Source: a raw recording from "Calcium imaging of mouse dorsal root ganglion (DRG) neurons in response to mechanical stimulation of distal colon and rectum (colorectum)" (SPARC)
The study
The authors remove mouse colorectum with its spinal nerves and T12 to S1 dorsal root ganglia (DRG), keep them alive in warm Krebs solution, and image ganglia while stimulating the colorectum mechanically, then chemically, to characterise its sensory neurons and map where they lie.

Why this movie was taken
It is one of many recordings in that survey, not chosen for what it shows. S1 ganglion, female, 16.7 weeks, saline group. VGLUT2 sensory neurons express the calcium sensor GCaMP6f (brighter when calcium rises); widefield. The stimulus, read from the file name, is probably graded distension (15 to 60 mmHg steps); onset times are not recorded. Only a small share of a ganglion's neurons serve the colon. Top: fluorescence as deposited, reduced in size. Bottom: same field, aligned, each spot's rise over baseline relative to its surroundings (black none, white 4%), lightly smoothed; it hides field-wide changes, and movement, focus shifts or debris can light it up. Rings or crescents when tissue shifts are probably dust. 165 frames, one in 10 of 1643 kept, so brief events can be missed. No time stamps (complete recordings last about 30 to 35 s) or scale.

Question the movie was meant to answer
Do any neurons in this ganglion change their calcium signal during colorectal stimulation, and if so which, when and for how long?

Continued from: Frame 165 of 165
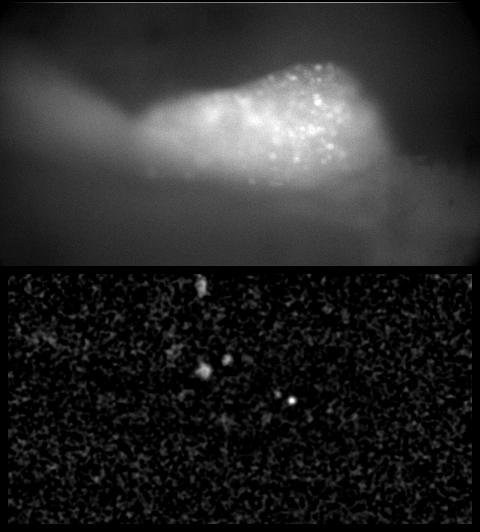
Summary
Stretch of the gut wall should make colorectal afferents fire. Spikes that invade their S1 somata admit calcium, which GCaMP6f reports until pumps clear it. The neurons stayed quiet until about frame 33 (7 s, assuming a typical recording length). A few then loaded calcium in four bouts starting near frames 33–38, 75, 114 and 152, about 7–8 s apart; the fourth was still running at the end. Most visible somata stayed quiet throughout.

The ganglion itself gives the missing stimulus clock. It is displaced by a small fraction of a soma's width at about frames 34, 73, 112 and 151, holds for about 28 frames and slips back near 62, 100 and 141. Each bout starts within a few frames of a displacement and dies away around or soon after its release. Other distension recordings of this ganglion show four such displacements with bouts, in one case growing step by step; a shear recording shows a single early bout.

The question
Partly answered, and more firmly than frame-by-frame viewing allowed. Some neurons do change their calcium: about seven soma-sized sites rise and fall in place, by roughly 4–8% of local brightness after allowing for movement. The deeper cell is most reliable, in all four bouts (frames 47, 91, 121, 165), as is the outer upper-edge cell, which fires in short bursts (47, 87, 121, 165). The inner edge cell is strong only in the first bout (47), brief in the second and fourth. The cell beside the deeper one is clear in the second and fourth (91, 96, 165); the sharp-cluster cell is strong in the first two (58, 91), intermittent later. A lower-side cell is clear in the second (85). The nerve-end cell is absent in the first, blurred in the second and strong in the third and fourth (121, 165); it is a bright responder at another focal depth, so it is probably a neuron. Signals last about 1–6 s. Distension is the likeliest cause. Most of these sites also rise during colorectal shear, which supports colonic targets, but pressures were not recorded and axons were not traced.

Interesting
1. The bouts follow four evenly spaced pulls on the preparation. A published version of this preparation used 5 s steps of 15, 30, 45 and 60 mmHg and had nifedipine in the bath to begin with (PMC6513768), so rhythmic contractions are unlikely. I am confident of the link to displacement, less so of the pressures. Logging pressure with each frame, and a sham run with the valves cycling but the gut disconnected, would test it.

2. Membership changes between bouts without simply growing: the inner edge cell drops back after the first, the nerve-end cell joins from the second, and the third recruits the cell beside the deeper one only weakly. Thresholds, adaptation or shifting receptive fields could explain this. I am moderately sure. Repeated identical and randomised steps, with cells tracked by position, would test it.

3. The cell beside the deeper one bursts late in the second step (frame 96) while the ganglion is still, and in other recordings it is active before any displacement. It may combine ongoing firing with a distension response, whereas the deeper cell looks tightly driven. Two lower-side sites rise around the release (99–106), perhaps on unloading, seen only once. Long baselines without distension and controlled release, analysed at full frame rate, would separate these.

